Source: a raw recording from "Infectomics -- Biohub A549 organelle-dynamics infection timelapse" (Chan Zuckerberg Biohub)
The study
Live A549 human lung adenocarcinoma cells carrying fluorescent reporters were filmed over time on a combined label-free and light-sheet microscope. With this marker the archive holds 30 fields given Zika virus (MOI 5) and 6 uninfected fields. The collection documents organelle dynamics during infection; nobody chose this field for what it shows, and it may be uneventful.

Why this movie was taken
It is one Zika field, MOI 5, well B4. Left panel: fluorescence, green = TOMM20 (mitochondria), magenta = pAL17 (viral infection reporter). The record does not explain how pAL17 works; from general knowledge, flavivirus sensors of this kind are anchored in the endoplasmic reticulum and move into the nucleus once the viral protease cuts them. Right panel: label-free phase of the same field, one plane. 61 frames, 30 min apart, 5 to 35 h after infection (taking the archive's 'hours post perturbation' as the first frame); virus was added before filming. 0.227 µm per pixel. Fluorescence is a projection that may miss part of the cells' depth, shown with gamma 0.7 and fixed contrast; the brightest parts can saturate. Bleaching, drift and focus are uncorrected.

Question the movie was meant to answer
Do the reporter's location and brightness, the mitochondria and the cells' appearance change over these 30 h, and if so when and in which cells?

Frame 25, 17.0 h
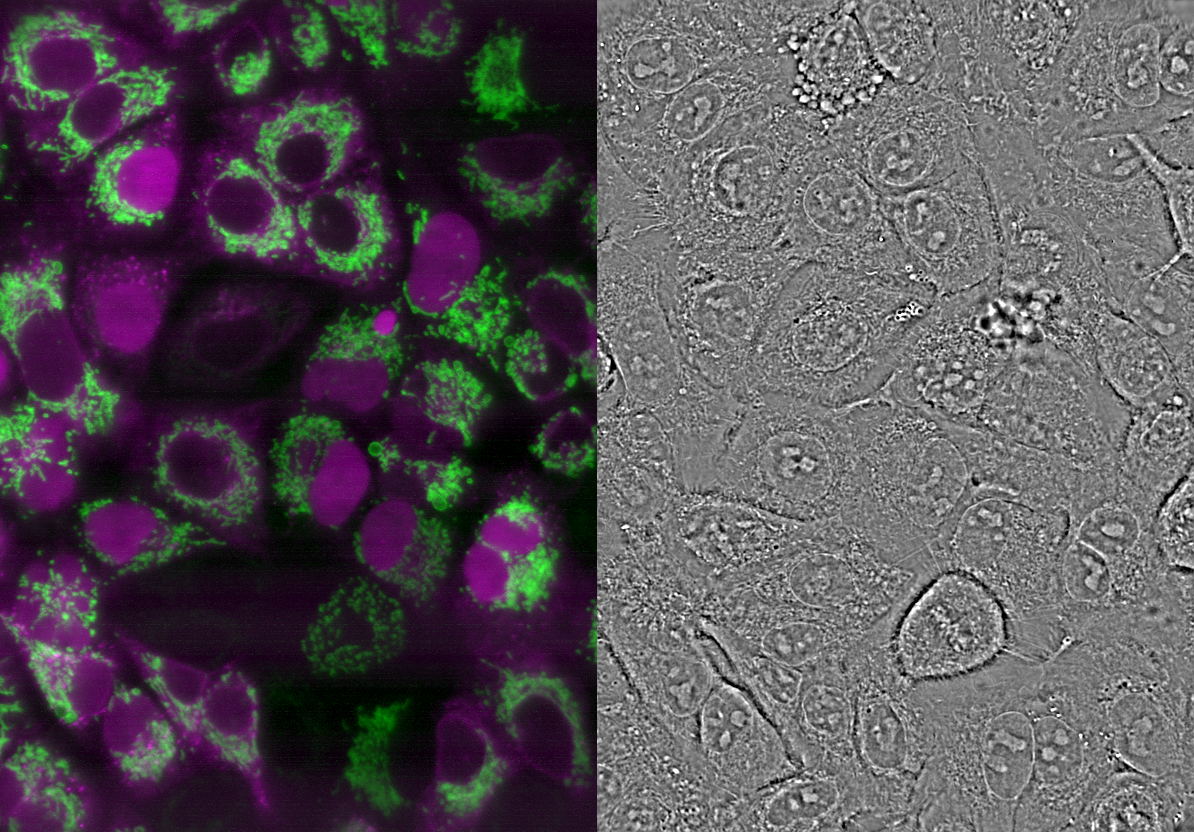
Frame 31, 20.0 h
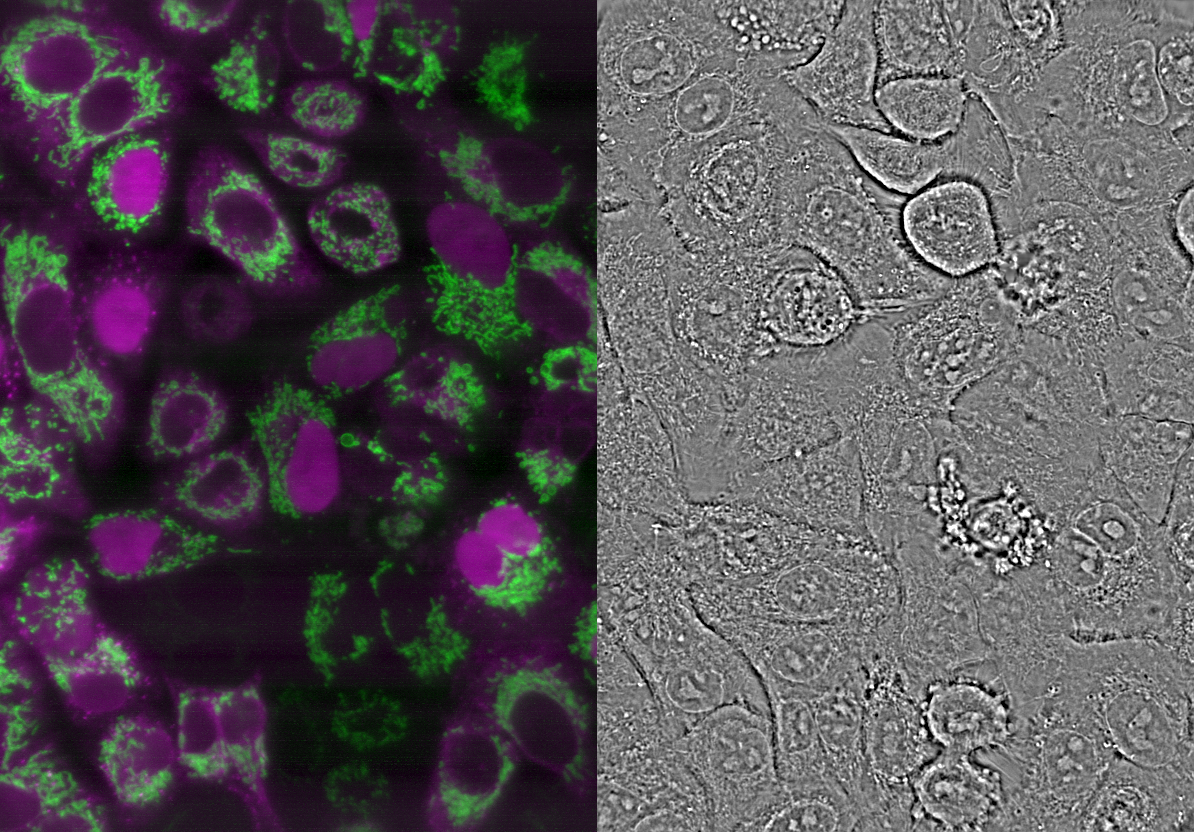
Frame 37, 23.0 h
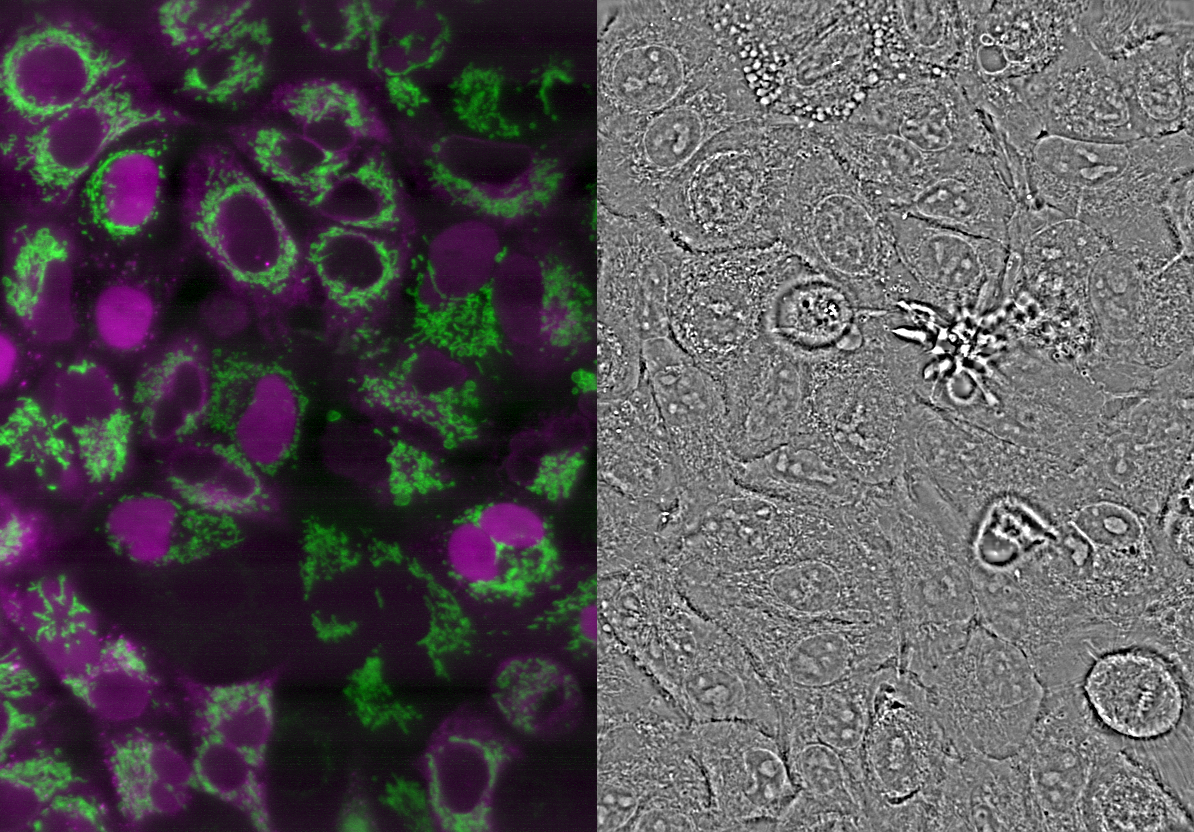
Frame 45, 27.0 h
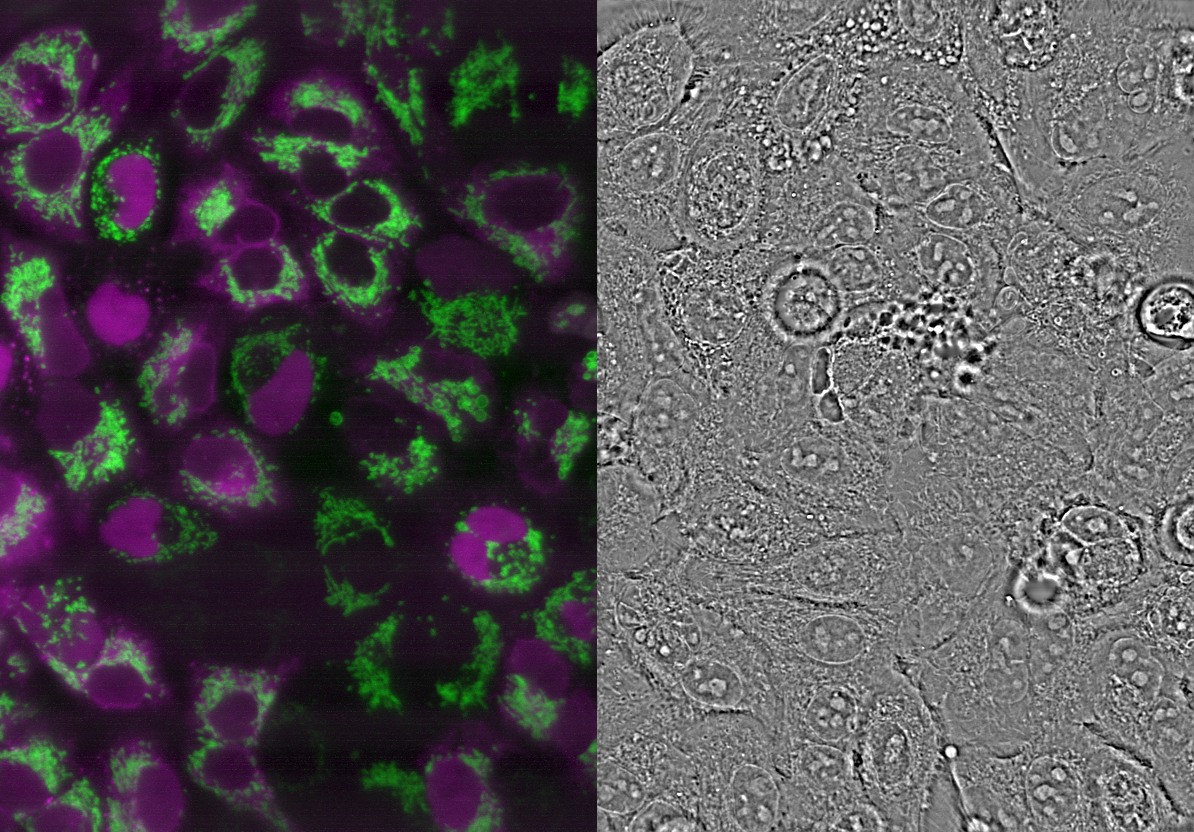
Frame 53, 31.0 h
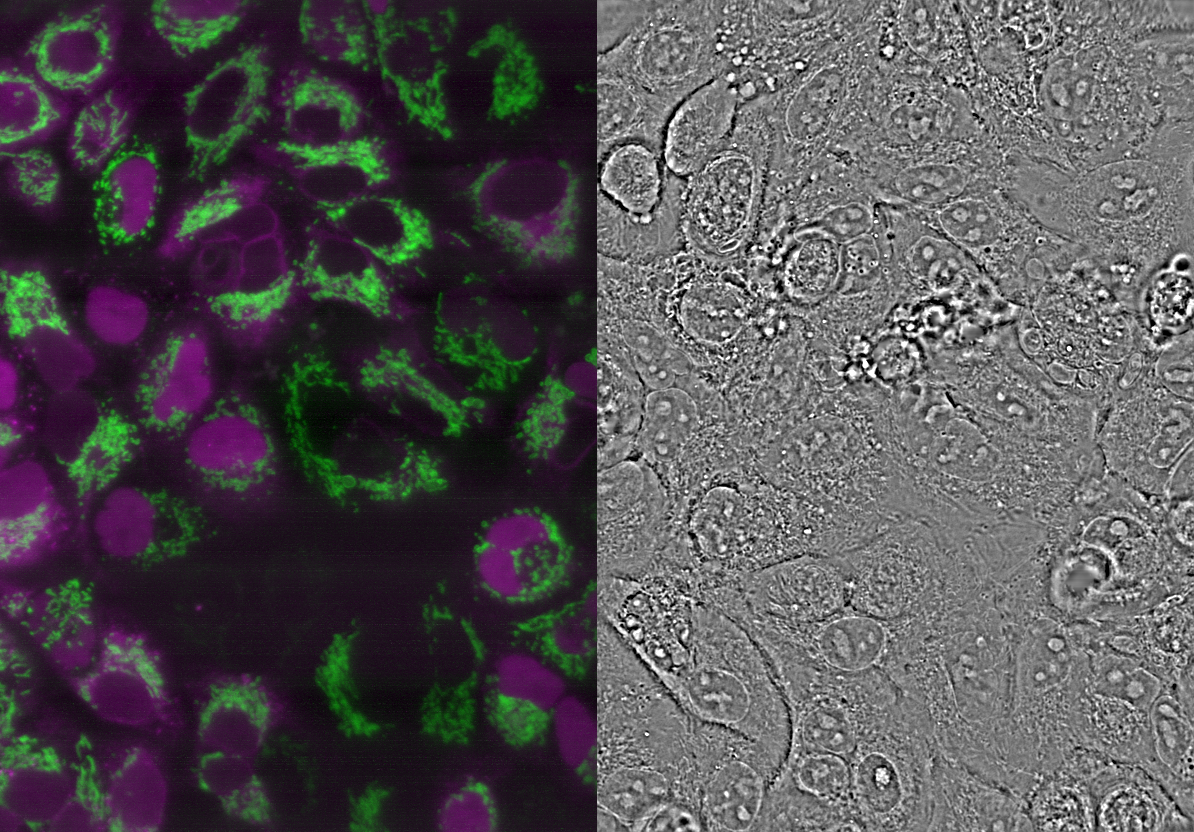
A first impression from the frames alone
In two unrelated lineages the sensor switch comes about six hours after mitosis, as if division sets the time. Seen: the 20 h sisters rebuild dark nuclei and begin filling them together at about 26 to 27 h. At lower right, a cell that re-formed a dark nucleus after the 23 h mitosis fills it by 29 to 30 h, as does a neighbour that may be its sister. The lag is similar in both. Inference: an inherited infection may only build up protease once cells re-enter G1, or mitosis may pause viral translation and reset ER replication sites. Earlier responders such as the binucleate cell switched without a division in view, so mitosis is not required. With two lineages, chance or shared infection age explains this equally well.

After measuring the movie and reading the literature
Division does not set the infection sensor's clock
In nine Zika-infected cell lineages the delay between division and the infection sensor switching on ran from about 2 to 20 hours, so division is not a fixed timer; daughters of one cell often switched within a few hours of each other, but not always.

First, what was not established: sister synchrony was not tested on pairs chosen blind to outcome, and the distance-matched comparison was not significant (p=0.16).

The reader saw two divisions followed by sensor switching and proposed that mitosis starts a roughly six-hour clock. The divisions, dark re-formed nuclei and later filling are all there. The equal lag is not. I scored a switch when the nucleus became as bright as the mitochondria-rich cytoplasm. The left-centre sisters divided at 19.5 h and switched 8.5-10 h later; the lower-right pair divided at 23 h and switched 3-5 h later. A neighbour beside that pair, seen undivided from 5 h, switched at 26 h all the same.

Across nine lineages in main, A4 and B2 that divided and then switched, lags run from 2.25 to 19.5 h, a spread no narrower than random re-pairing gives (p=0.66). Tracked daughters born at 17-24 h in main and B3 were still dark at 35 h, so division is not sufficient. Twenty-seven tracks with no division noted switched at 8.5-19.5 h, so it appears unnecessary; published sensors start at about 8-9.5 h. The uninfected field shows no bright filled nuclei. Some short lags may only be cleaved sensor returning after mitosis. A modest cell-cycle influence remains possible.

Sisters tended to agree. By the crossing criterion, 8 of 8 seeded pairs differ by 0-2 h, against a median 10.5 h for unrelated divided cells of the same field (permutation p=0.00015). Four results weaken this. Pairs were seeded from filled nuclei, which favours synchrony. By half-rise, 3 of the 8 differ by 3 h. One A4 pair, re-seeded from birth, reads about 5 h apart. And a ninth pair, in B2, has one daughter switching at about 31 h while the other is still dark at 35 h. Locality also competes: sisters lie within 21 µm, and the seven other pairs that close differ by a median 2.5 h. Inherited infection age or load is therefore inference; nothing here measures either. Stacked ER in the projection can shift crossings, though it cannot explain nuclei that fill only in infected fields.

No paper accompanies the record. The nearest one opened, PMC5850402, uses the same sensor principle in Zika-infected A549 cells; the passages read report onset times but not sisters or lag from mitosis. The timer is not supported. The next step is to follow every mitosis forward in all 30 infected fields, with distance-matched controls.

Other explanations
1) Fixed post-mitotic timer of about 6 h: lags 2.25-19.5 h in 9 lineages, permutation p=0.66. About 5%. 
2) Weaker cell-cycle influence (switch favoured in G1, or delayed by mitosis) blurred by variable infection age: not excluded. Divided cells fall into early (11.5-14.5 h) and late (24.5-29.5 h) groups, most undivided ones at 8.5-19.5 h; but sampling was not exhaustive and late switchers have had longer to divide. About 20%. 
3) Re-import artefact: envelope breakdown releases already-cleaved sensor, which returns after division. Plausible for short lags (A4 track 5 is rising before its 13.5 h metaphase and bright by 15 h), not for the main lineages, dark before and for hours after. About 30% for the shortest lags. 
4) Shared locality, not lineage: sisters lie 14-21 µm apart; the seven other pairs that close differ by a median 2.5 h (p=0.16). Some may be unseen sisters. In main the two unrelated lineages also switch within about 3 h of each other, so that field does not separate the readings. About 35%. 
5) Seeding bias: pairs chosen because both nuclei were filled look more synchronous than all pairs would. Probably contributes; size unknown. 
6) Bleaching or display effect: field magenta falls, opposite to the rise; control shows no filling. Rejected for the switch itself.

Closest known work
PMC5850402 (passages opened), the nearest: A549 cells with a Zika protease-cleaved ER-anchored NLS-GFP; nuclear GFP first seen at 8-9.5 h, none in mock. Same cells, virus and sensor principle. The passages do not relate the switch to division or sisters and name mitosis only as a future use. Left as new: only the lag-from-division and sister comparison. 
PMC9640912 (passages opened): FlavER in dengue-infected cells, start about 8 h, half-maximum about 14 h; no lineage analysis in the passages read. 
PMC5671993 (abstract only): herpes simplex gene-expression onset varies by over 3 h between cells; different virus, no sisters in the abstract. 
PMC5180086 (abstract only): Zika causes mitotic abnormalities in neural progenitors; the reverse direction. 
PMC6104138 and PMC5296350 (abstracts only): enterovirus production higher in G0/G1-synchronised cells; bulk, another family. 
PMC6039982 (abstract only): lineage correlations in toxin-treated A549 cells; no virus.

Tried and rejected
Automatic detection of filled nuclei: rejected, similar counts in the control; replaced by hand-chosen seeds with template tracking checked on strips. N/C before about 8 h is unreliable: thick cells and bright puncta raise it. Dropped: A4 track 7 (runs over mitochondria; its N/C and half-rise would put it 2 and 4.5 h from its sister), A4 track 5 (sister not followed), main track 12 (lost; replaced by hand points and direct viewing), B2 tracks 2, 3, 9, 10 (uncertain mother). B2 track 7 is noisy before 12 h. A4 tracks 12-13, multilobed nuclei filling at 22-23 h after a rounded stage, may be a failed division; not pursued. Distance-matched sister test: not significant. Following all mitoses forward, without regard to outcome: not run. Timing error: tracker and hand points differ by up to 1 h in main; two tracks of one presumed A4 cell differ by 2.5 h. Could processing produce it? The projection stacks ER over the nucleus and can raise N/C and blur the crossing, so small differences between sisters are uncertain; it would not turn dark nuclei bright only in infected fields. Gamma was inverted; 30 min sampling and one phase plane limit mitosis times to about half an hour. The text excerpt of the movie skipped frames; I used all 61.

